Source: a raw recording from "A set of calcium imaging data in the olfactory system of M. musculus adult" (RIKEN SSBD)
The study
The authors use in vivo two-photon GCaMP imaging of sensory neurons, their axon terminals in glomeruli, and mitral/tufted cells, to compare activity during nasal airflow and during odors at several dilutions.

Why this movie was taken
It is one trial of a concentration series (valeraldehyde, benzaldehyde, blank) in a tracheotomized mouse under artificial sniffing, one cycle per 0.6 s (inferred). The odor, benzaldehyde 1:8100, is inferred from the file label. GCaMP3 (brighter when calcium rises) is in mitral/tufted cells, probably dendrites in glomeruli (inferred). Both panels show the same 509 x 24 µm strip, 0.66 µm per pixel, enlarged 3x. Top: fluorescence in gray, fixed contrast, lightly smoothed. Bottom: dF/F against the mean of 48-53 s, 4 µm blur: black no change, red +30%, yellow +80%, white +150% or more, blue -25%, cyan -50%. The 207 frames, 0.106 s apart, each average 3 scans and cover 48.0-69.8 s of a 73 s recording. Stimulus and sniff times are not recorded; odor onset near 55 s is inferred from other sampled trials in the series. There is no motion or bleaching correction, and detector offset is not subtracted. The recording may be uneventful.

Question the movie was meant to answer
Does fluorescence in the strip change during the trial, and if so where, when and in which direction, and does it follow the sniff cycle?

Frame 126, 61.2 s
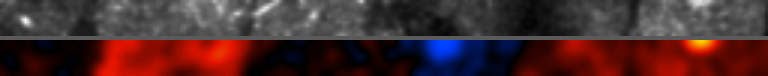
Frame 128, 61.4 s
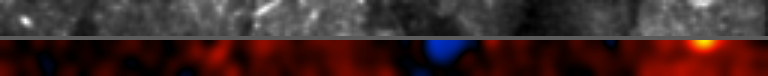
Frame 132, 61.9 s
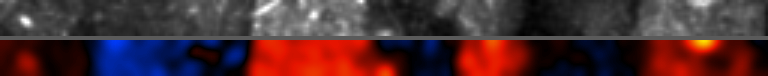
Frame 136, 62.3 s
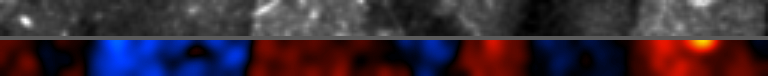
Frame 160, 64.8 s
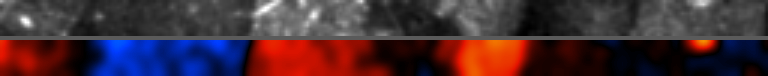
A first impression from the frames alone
Strongly excited glomerulus falls below baseline and loses its sniff rhythm after odor, while a second excited glomerulus does not. In the frames the large domain goes from clear sniff-paced odor bursts to 13-17% below its pre-odor mean by about 62.3-64.8 s. Its 0.6 s pulse nearly disappears (about 2% against 11% before odor) and small pulses return only from about 65.6 s. The domain beyond the gap was also driven to about +80% but returns close to its mean with its usual weak pulse. The depression is therefore specific to one glomerulus and does not follow from excitation alone. Loss of both level and rhythm suggests that airflow-driven receptor input is adapted, or that tufts are held down by inhibition or an after-hyperpolarization. A 1:300 trial reportedly entered the same state during odor, which points to accumulated drive rather than odor removal. The mechanism is inference.

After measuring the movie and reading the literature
After odor, an excited glomerulus ignores the sniff
After a faint odor strongly excites one relay unit of a mouse's smell center, that unit goes dim and stops following the still-running artificial sniffs for about four seconds; four to five of the 14 strongly excited unit-trials in four odor movies do this, so strong excitation alone does not cause it.

What is not tested comes first: no sensory-terminal or glutamate imaging and no drug is available here, so the cause of this effect stays open.

Before odor most glomerular domains brighten slightly with each artificial sniff. In the benzaldehyde 1:8100 trial one ~100 µm domain, A, responds with large sniff-paced bursts. Afterwards it falls below its pre-odor level and its pulse nearly vanishes, from 9.3±0.3% to 1.7±0.2%. A measure independent of sniff frequency and phase agrees (0.19 of pre-odor). Neighbours B and D pulse more strongly than before and sniff intervals stay normal, so the sniffs continue. E, also strongly excited, returns to baseline with a normal pulse. The first reader's observation is confirmed. Depth is -13 to -26% depending on the unknown black level; the rhythm loss is unaffected. Bleaching, motion, excerpting or 3-scan averaging would not silence one domain and spare its neighbours.

Across four odor trials and a blank, 14 domain-trials are strongly excited. Four go silent afterwards by a strict criterion, five by a looser one; none in the blank. A does so in all three benzaldehyde trials, E after valeraldehyde, B (borderline) after benzaldehyde 1:300. At 1:300 and 1:100 A is silent already during odor, and silence lasts longer, but this dose trend rests on one glomerulus and three single trials. I withdraw F, counted earlier: a shortened sniff cycle had produced its apparent loss of rhythm.

Several results count against a simple adaptation account. Nine or ten of 14 excited domain-trials do not go silent, and peak drive predicts neither level nor rhythm. D enters the same state during odor in three of four odor trials without excitation. F falls below baseline while keeping its pulse. I therefore lower receptor-side adaptation or spike block to about 50%, with inhibition at 35%. In favour of adaptation: A's depth is similar across doses, and the rest of the strip averaged near baseline during the Val E and Bz 1:300 episodes; against, it was about +20% in the other two.

The nearest opened paper, PMC8059884, reports concentration-dependent adaptation, reduced inhalation coupling and suppressed M/T calcium with reduced glutamate. What may remain new is the seconds-long loss of airflow response after odor in some excited glomeruli. The likely source, Iwata et al. 2017, and Lecoq 2009 could not be read, so priority is not established. One mouse, single trials: a clean new case of a known kind.

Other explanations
(1) Inhibition of the tufts, lateral or intraglomerular, about 35%. For: D is silenced in 3 of 4 odor trials without excitation; in Bz 1:8100 B and D rebound to +35 and +51% and the rest of the strip is at +21% while A is silent; at Bz 1:100 the rest is at +19%. B's rebound fades from +38 to +8% as A begins to recover. Against: E goes silent after Val 1:8100 with the rest of the strip at +0.3%, A and B after Bz 1:300 with +4 and +1%; D remains +38 to +50% while A recovers. Averages can hide active neighbours (E is +99% in Bz 1:300), and glomeruli outside the strip are unseen. (2) Intrinsic after-hyperpolarization, about 8%. For: silence at 1:8100 follows excitation. Against: A falls silent during odor at higher doses; similar drive has different after-effects. (3) Residual odor blocking or inhibiting that receptor, about 5%: could prolong silence at 1:100, but at 1:8100 the full odor excites A. (4) Imaging or display artefact, or stopped sniffing, about 2%: contradicted by simultaneous pulses next door, stable registration and sniff intervals.

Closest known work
Nearest opened: PMC8059884, glutamate and calcium on mouse M/T dendrites. Same: adaptation strongest at highest concentration, inhalation coupling reduced with concentration, suppressed M/T calcium usually with glutamate below baseline. Left as possibly new: loss of the airflow-locked response lasting seconds after odor in some excited glomeruli but not others; passages read do not describe it. Others opened in passages: PMC8474650, M/T adaptation across odor pulses with relatively stable receptor input, which favours a bulb contribution and counts against my leading explanation; PMC5719977, mitral adaptation to continuous odor, no airflow rhythm in passages read; PMC11908152, non-monotonic M/T glomeruli attributed to inhibition rather than rapid adaptation, also favouring the rival; PMC13116878, basal glomerular activity partly depends on airflow. Not openable: PMC6666444 (Lecoq 2009; title only: peripheral adaptation at high concentration) and PMC3761593 (Patterson 2013; title only: odor 'afterimage'). Abstract only: PMC4463813, mitral after-hyperpolarization.

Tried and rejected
Retracted: F during Bz 1:100, counted as silent in my first report. Its apparent rhythm loss came from a fitting window spanning a shortened sniff cycle (0.42 s at about 61.3 s); in windows clear of that cycle its rhythm ratio is 0.78-0.97. Bz 1:300 B is borderline (0.38). Retracted: claim that E's comparable drive gives a clean contrast (see novel_case). Rejected: uniqueness to one glomerulus; drive alone as predictor; global dimming, motion, focus and stopped sniffing. Temporal averaging of 3 scans is unlikely to produce the loss, since the same averaging shows pulses in neighbours. The blank is not inert: L +29% and A +17% at odor time, so valve or residual odor effects exist. dF/F is relative to 48-53 s, and A is already -2% by 48-55 s. A wrong PMC id opened an unrelated paper and was ignored; two searches were refused.

